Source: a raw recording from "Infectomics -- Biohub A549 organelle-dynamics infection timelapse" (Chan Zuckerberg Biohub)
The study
Live A549 human lung adenocarcinoma cells with a fluorescent organelle reporter and, in most wells, a viral-infection sensor are filmed on a combined label-free and light-sheet microscope, uninfected or infected with a flavivirus. For this marker the record lists 12 uninfected fields and 12 dengue fields (MOI 5).

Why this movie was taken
It is one uninfected control field (well B4, no virus or vehicle added), for comparison with dengue-infected wells; it was not chosen for any event and may be uneventful. Top panel: fluorescence, green = TOMM20 (mitochondria), magenta = mCherry viral sensor. Bottom panel: label-free phase, same field, one plane. From general knowledge, not the record, such sensors are anchored in the endoplasmic reticulum and enter the nucleus once cut by the viral protease. 50 frames, 28 min apart, from 4.5 to 27.37 h after the other wells were infected (taking the archive's time as the first frame); 0.189 µm per pixel. Fluorescence is a projection that may not span the whole cell depth, at gamma 0.7 and fixed contrast; the brightest parts can saturate. Bleaching, drift and focus are uncorrected. Fields of one well may overlap.

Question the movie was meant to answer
Without virus, how do the mitochondria, the sensor's distribution and the cells' shape and behaviour look over about 23 h, and does any of it change?

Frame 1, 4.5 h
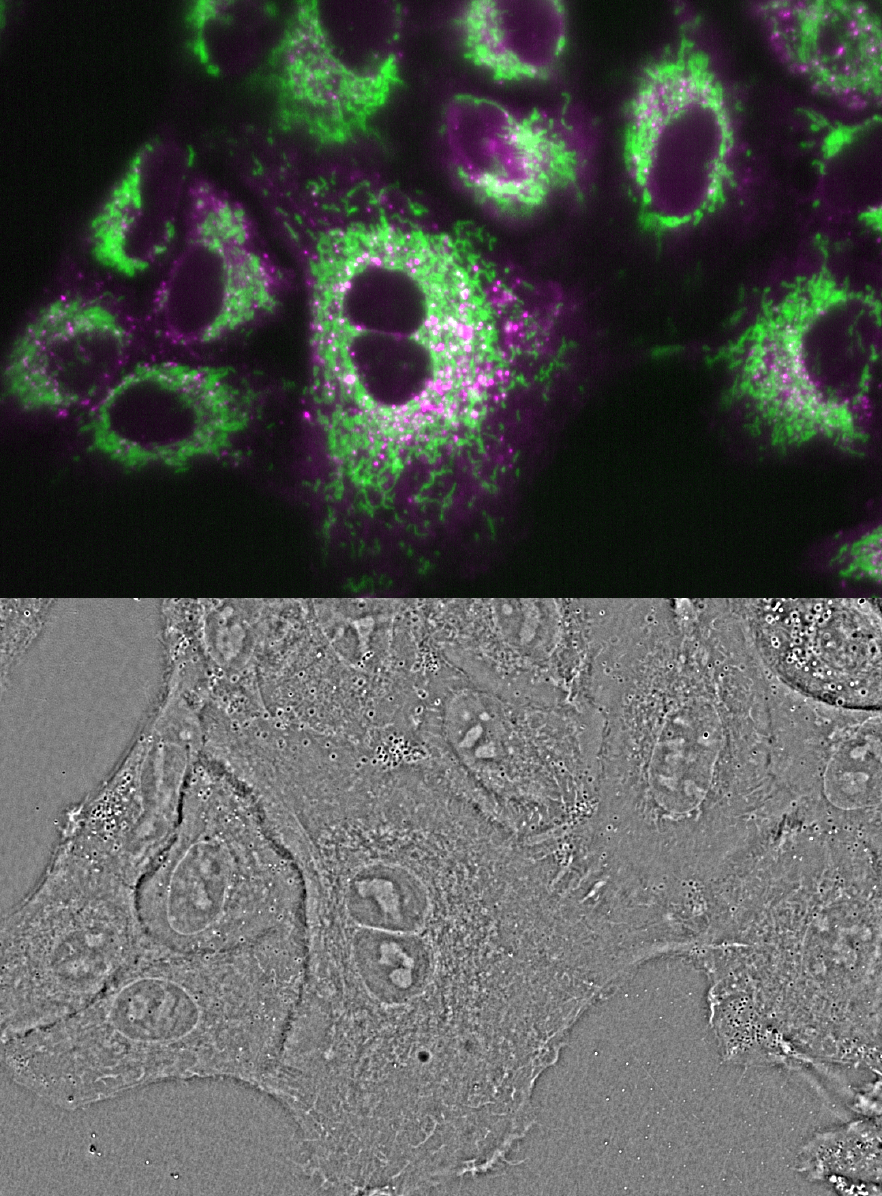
These are A549 lung adenocarcinoma cells, an epithelial line that spreads into flat, loosely joined islands. TOMM20, a receptor of the outer-membrane import machinery, outlines their mitochondria, which normally move along microtubules and constantly fuse and divide. The mCherry sensor is thought to be held in the ER until a flaviviral protease cuts it and frees it to enter the nucleus. With no virus here, the movie asks how far mitochondria, sensor and cell shape drift on their own.

At the start the cells look healthy: they are well spread with free edges facing bare substrate, and their nuclei have smooth outlines and prominent nucleoli. Mitochondria crowd around the nuclei, often to one side, and in the large central cell thin out into separate threads toward the periphery, where the cell is flatter. That cell has two closely pressed nuclei, probably from an earlier failed cytokinesis or cell fusion.

The sensor is largely excluded from its nuclei, as expected without cleavage. The faint haze over some other nuclei could be ER above or below them. Much of the sensor sits in bright puncta among the mitochondria, perhaps lysosomes accumulating degradation-resistant mCherry, so puncta alone do not indicate infection. Expression clearly varies between cells.

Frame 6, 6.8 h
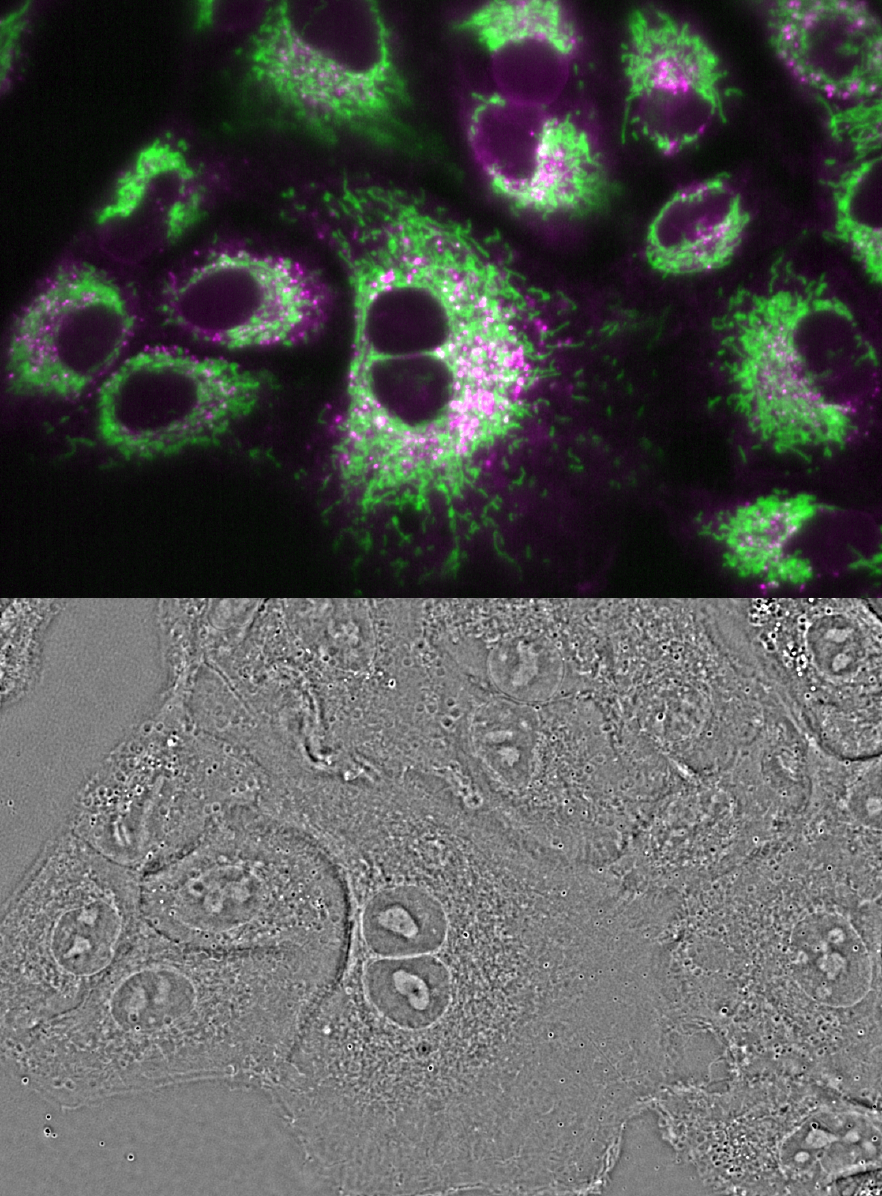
One cell near the upper right completes mitosis, showing that the uninfected culture is still proliferating. It stays flat until 5.9 h, then rounds up by 6.4 h with its nuclear outline gone and its mitochondria dispersed as short pieces around a dark centre, probably where the chromosomes sit. By 6.8 h two daughters have already flattened and re-formed nuclei, and both inherit mitochondria and sensor puncta. In other cells, mitotic kinases drive this fragmentation through the fission protein Drp1, helping to share mitochondria between daughters. The haze over the daughters' nuclei need not mean cleavage, since ER may overlie them.

Meanwhile the binucleate cell extends a broad, thin lamella across the bare gap toward its right-hand neighbour, probably by actin-driven protrusion. Only sparse mitochondrial threads follow, while most mitochondria and puncta gather on the advancing side of the nuclei. Behind it, a left-hand neighbour spreads up against its retreating edge. The binucleate cell's own nuclei still largely exclude the sensor.

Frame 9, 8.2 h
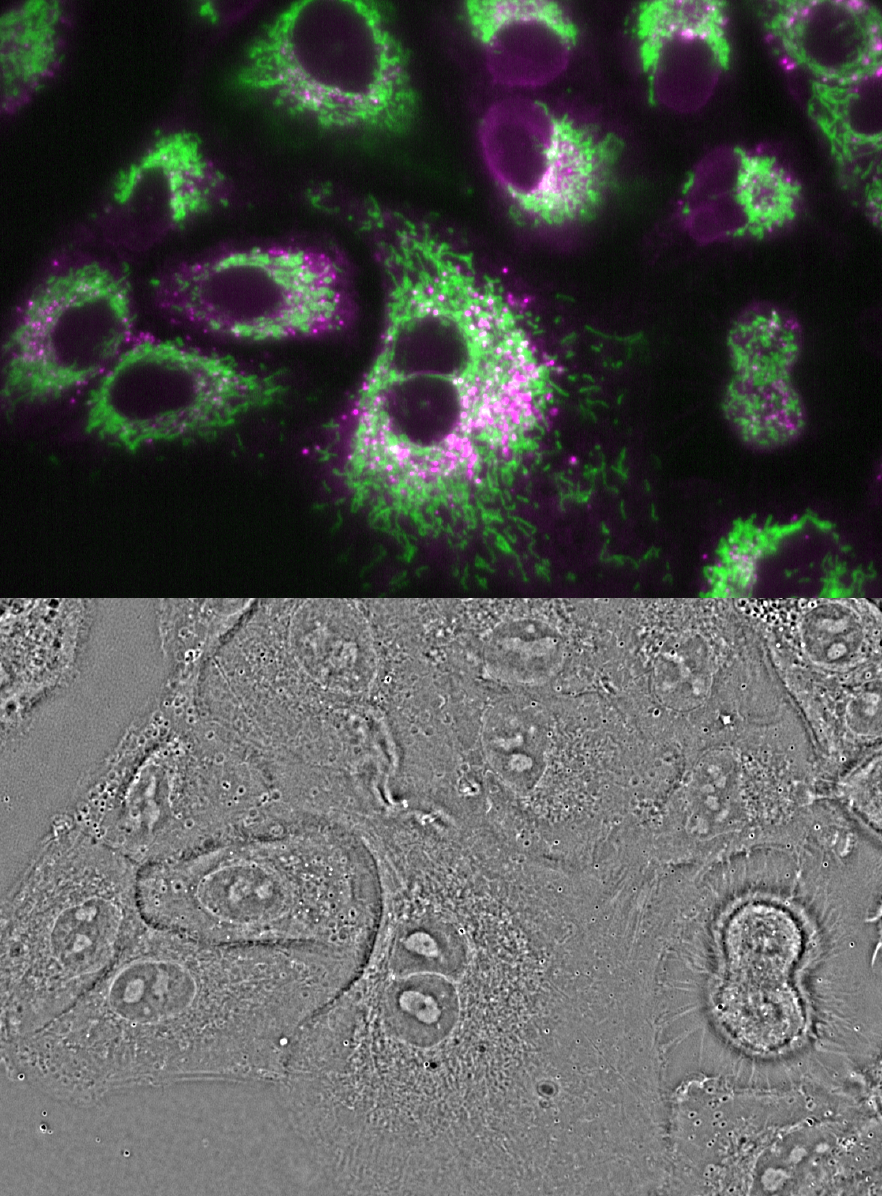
The binucleate cell's right-hand neighbour goes through mitosis, a second division in this control field. It is still flat with an intact nucleus at 7.3 h. By 7.8 h it is drawing in its margin, its nuclear outline has faded and mitochondria lie across the former nuclear region. By 8.2 h it is a tall dumbbell in cytokinesis, its furrow probably pinched by an actomyosin ring. Radiating retraction fibres hold it to the substrate, and in other cells such fibres guide spindle orientation and respreading. Short mitochondria and sensor puncta already occupy both halves.

The earlier division's daughters keep spreading, their mitochondria now gathered to one side of each nucleus. Sensor haze there fills a sharply nucleus-shaped area, so some nuclear mCherry is plausible as well as overlying ER. Without virus, faint nuclear signal alone is a weak infection readout.

The binucleate cell sends more mitochondrial threads into its lamella, probably along microtubules, as its nuclei shift slightly that way.

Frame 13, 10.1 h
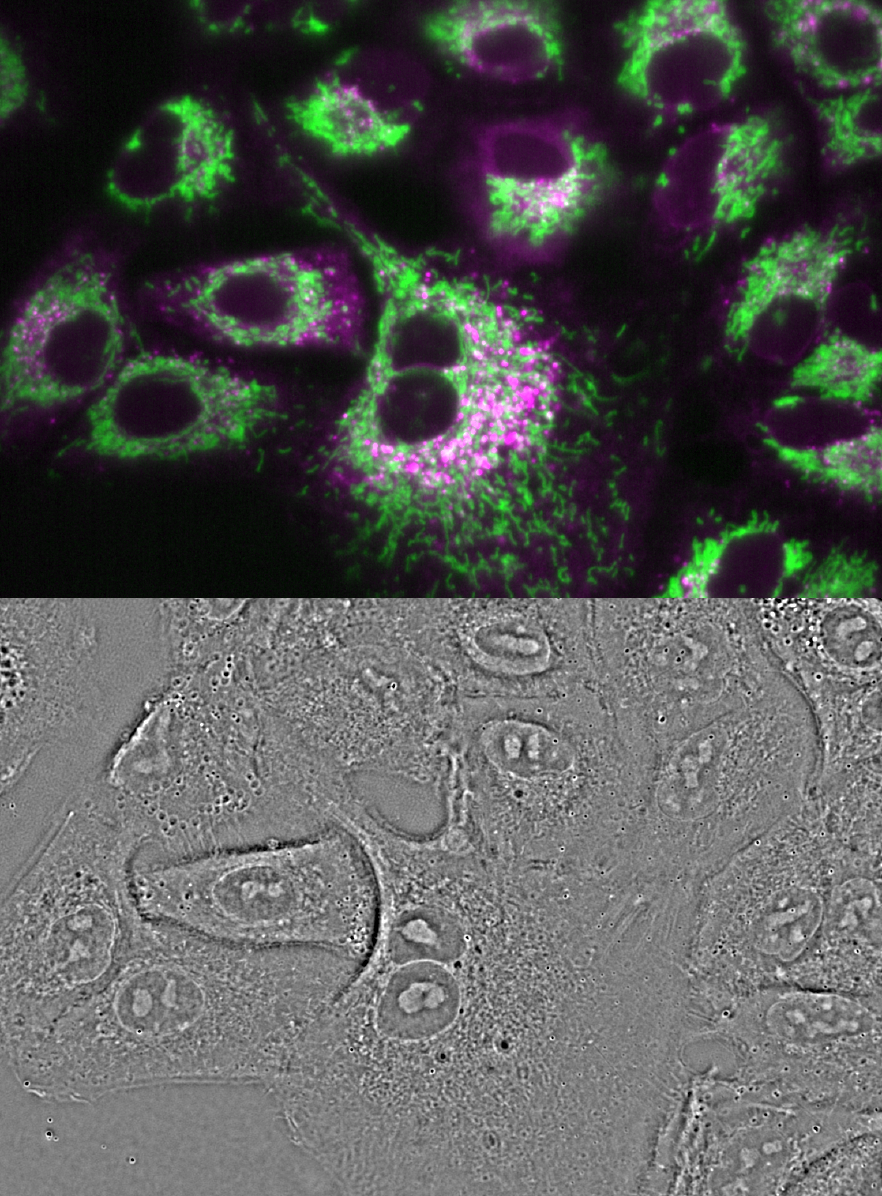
A third uninfected cell, above the binucleate cell, goes through mitosis, so division is routine in this control field. It is flat with an intact nucleus at 8.2 h, rounded with scattered short mitochondria at 8.7 h, and splitting at 9.2 h. By 10.1 h one daughter has flattened inside the field; the other lies at its upper edge.

The second division's daughters had re-formed nuclei and threadlike mitochondria by 8.7 h. They are mirror images, with nuclei facing the division plane and most mitochondria on the far side, where sensor puncta also first cluster. Centrosome-anchored microtubules probably gather both there, so one-sided mitochondria can simply reflect recent division.

As the third cell pulls away, a gap opens beside the binucleate cell, which keeps a thin tail carrying mitochondria, probably held by trailing adhesions. Its lamella remains sparsely filled and its nuclei still exclude sensor; their earlier slight shift toward the lamella has not continued.

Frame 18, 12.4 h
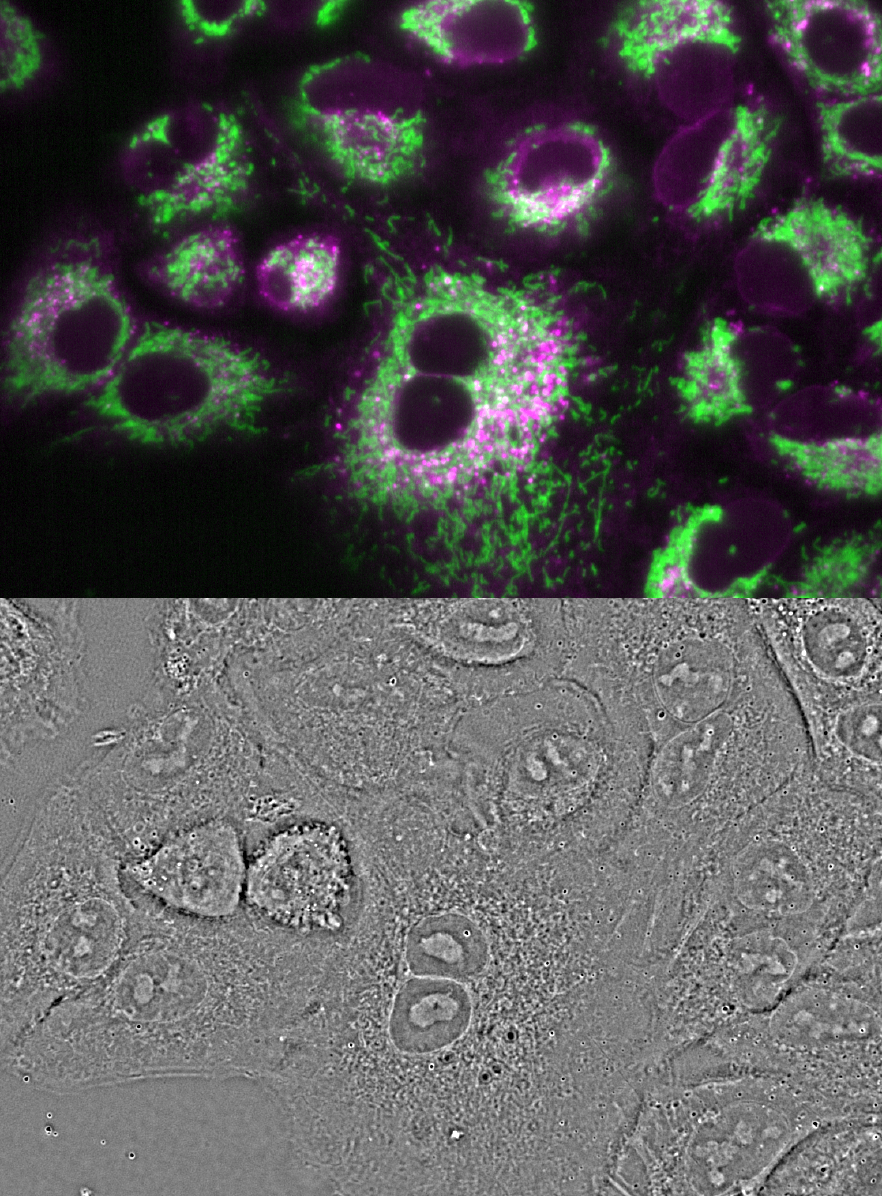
The left-hand neighbour of the binucleate cell divides, the fourth mitosis in this uninfected field. At 10.1 h it is spread with a clear nucleus, though bounded by steep edges as it has been since the start. By 10.6 h it has thickened and its nuclear outline and nucleoli are fading; at 11.0 h it is a ball with dispersed mitochondria and puncta, and by 11.5 h two separated bodies. Its daughters respread more slowly than the first pair: an hour later they remain compact and rough-surfaced, though the left one is starting to flatten. Neighbours have probably taken the vacated substrate, but the mother's own steep edges mean a compact shape may partly belong to this cell. Their brighter sensor probably reflects thickness.

As that cell rounds up, the binucleate cell stops being a concave edge. It spreads into the space, the bare gap above it closes by about 12 h, and the thin tail gives way to a broad sheet with scattered mitochondrial threads. Its mitochondria now ring the nuclei more evenly, its puncta are less one-sided, and its nuclei still exclude sensor.

To its right, another cell migrates in between the second division's daughters, its nucleus lying between theirs by about 11.0–11.5 h, so sisters need not stay neighbours in this loose sheet. The sisters themselves still keep their mitochondria on the sides facing away from each other, so this polarity outlasts division by about four hours.

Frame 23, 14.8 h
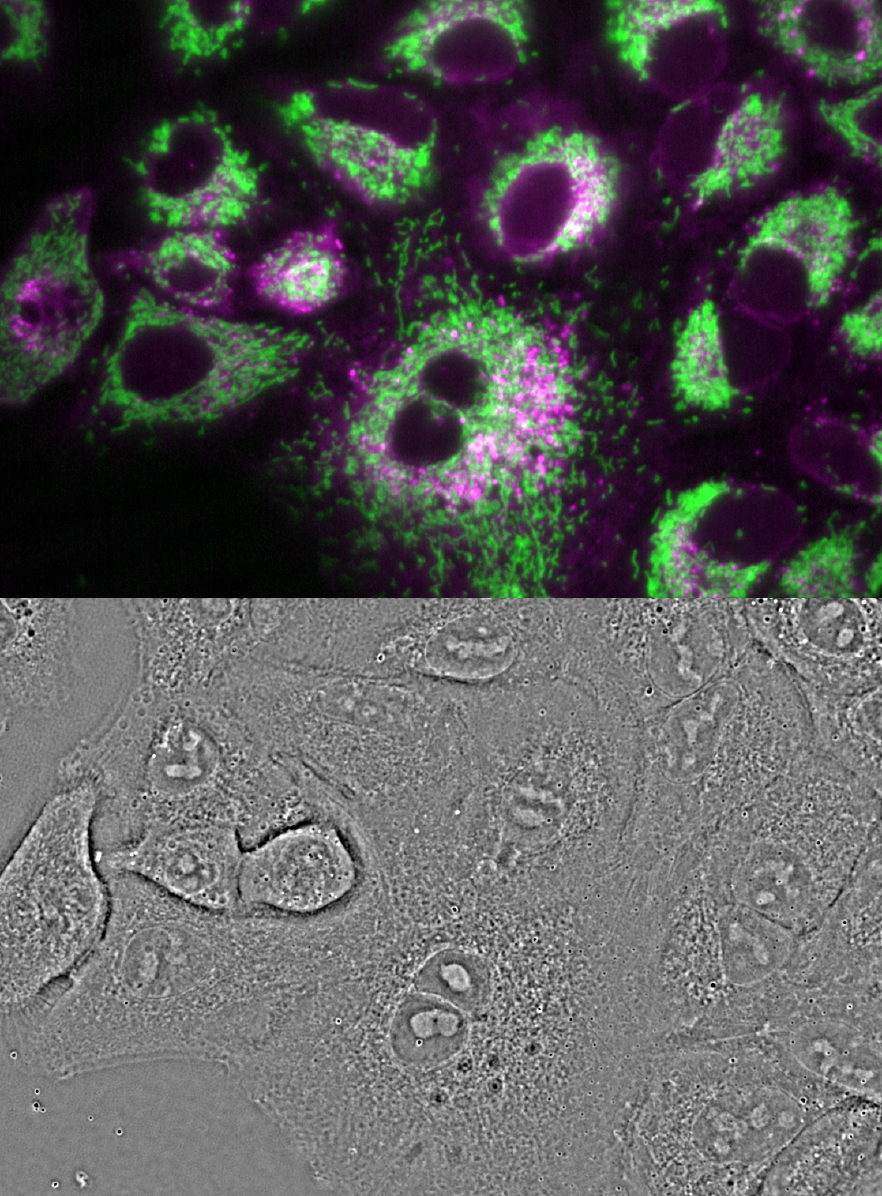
A fifth uninfected cell, at the left edge, is probably entering mitosis. At 14.3 h it is still spread, with a clear nucleus. By 14.8 h it has drawn in its margins and thickened, its nuclear outline is hard to find, and mitochondria and sensor invade the former nuclear area around a small dark centre. That fits nuclear envelope breakdown and loss of adhesion, but with no division yet, simple contraction remains possible.

The fourth division's daughters finally settle. The right one loses its rough, probably blebbing surface by about 13.8 h, suggesting its cortex has re-anchored to the membrane, yet both keep steep edges about three hours after separating. That is consistent with crowding, but their mother was steep-edged before it divided, so it may also be their own shape.

The binucleate cell's nuclear pair tilts, and more mitochondria scatter on its lower-left side, while its nuclei still exclude sensor. In the cell above and to its right, the dense mitochondria-sensor patch swings from beneath the nucleus to its right side, so one-sidedness can reorient within hours, perhaps with the centrosome or nuclear rotation.

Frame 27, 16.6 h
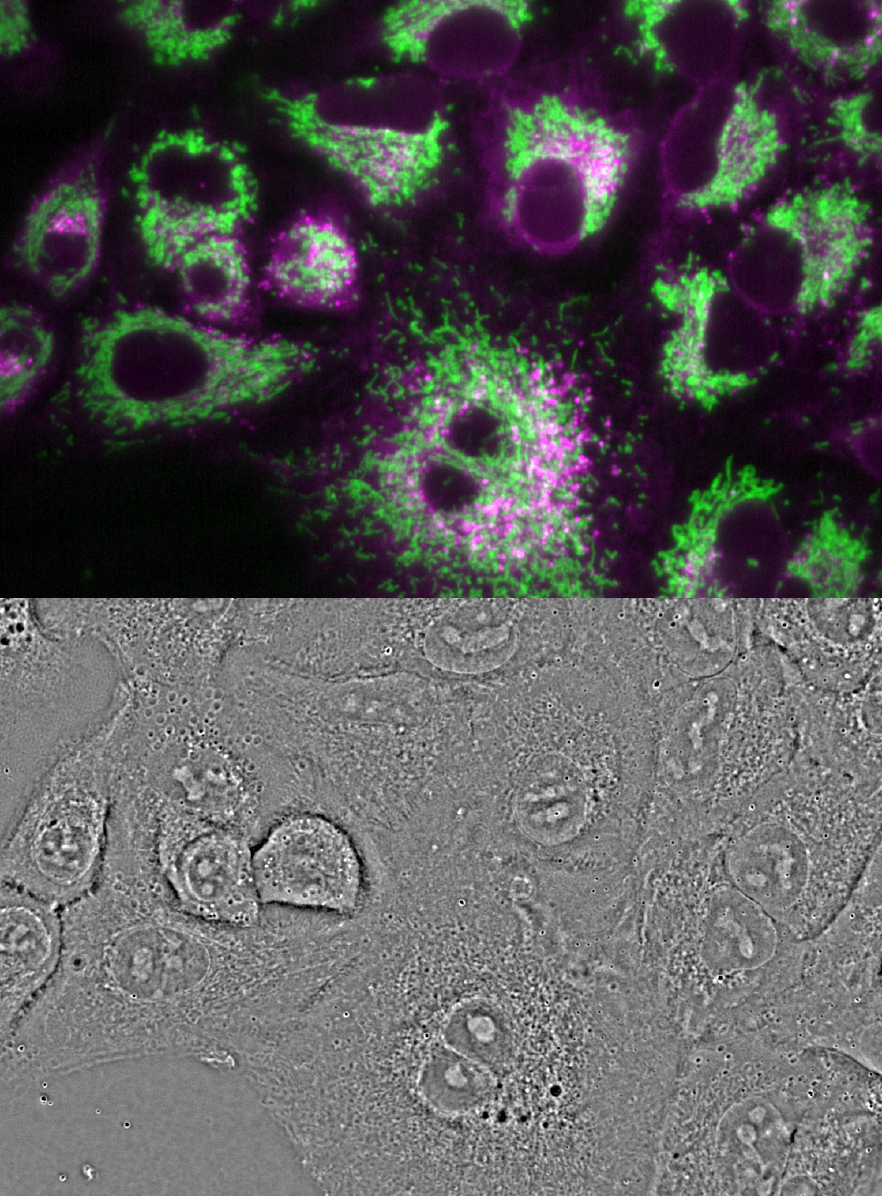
The fifth cell at the left edge was indeed entering mitosis. It goes from a thickened single cell at 14.8 h to two round bodies at 15.2 h, and by 16.2 h both daughters are flattening with re-formed nuclei. They respread much faster than the fourth pair, perhaps because they border open substrate; the fourth pair's right daughter is still steep-edged, and its sister has lost the thin process that reached toward the fifth cell. In the upper new daughter, sensor puncta already cluster on the side of the nucleus away from its sister.

The binucleate cell's nuclei shift downward together while nearby nuclei barely move, so this is probably cytoskeletal repositioning. Mitochondria now overlap the nuclear edges and cross between the nuclei, which still touch in phase, so they probably lie above or below them.

In the cell above and to its right, mitochondria withdraw from the nucleus's lower end, exposing a thin sensor rim. That fits sensor in the ER and continuous nuclear envelope, although nuclear haze remains.

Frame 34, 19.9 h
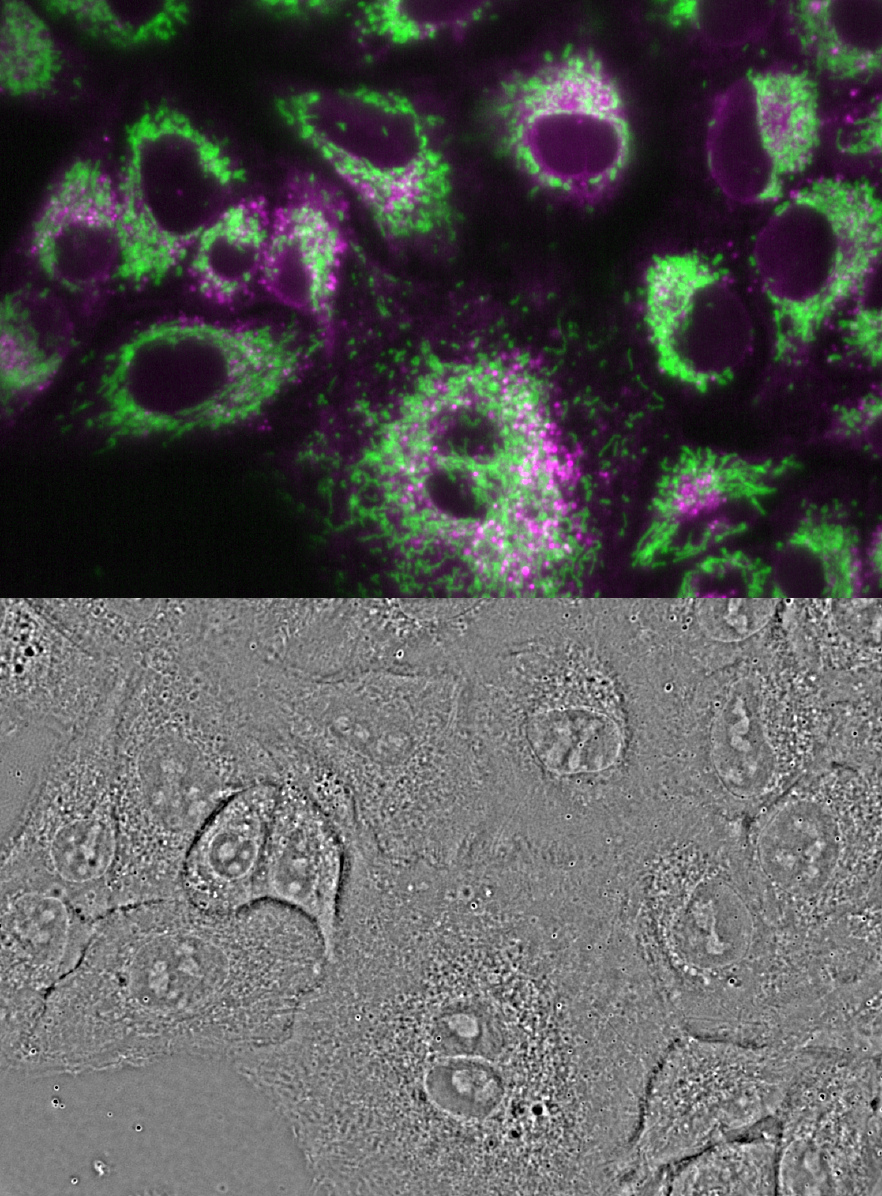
A sixth uninfected cell divides, near the lower-right corner, and quickly. It has an intact nucleus at 19.0 h, with long looping mitochondria on one side, and is a ball held by retraction fibres at 19.4 h. By 19.9 h two flattening daughters share a tight border. Its scattered mitochondria become threads again in the upper daughter, where sensor puncta gather centrally.

The fourth pair relaxes only partly. The right daughter thins enough for its nucleus to show clearly by about 17.6 h, and the sisters meet along a straight contact, but the pair stays compact and steep-edged.

In the cell above and to the right of the binucleate cell, the mitochondria-sensor patch moves from the nucleus's right side to its top. The nucleoli tilt the same way, supporting nuclear rotation. The patch briefly indents the nucleus around 18.5–19.0 h, perhaps through centrosome-linked microtubule forces.

The second pair's upper daughter keeps its mitochondria one-sided over 11 h after division, although the cap has moved from above the nucleus to its right; its sister has left the field, and the cell that wedged between them carries a one-sided cap of its own. The binucleate cell still has not divided, and its nuclei exclude sensor.

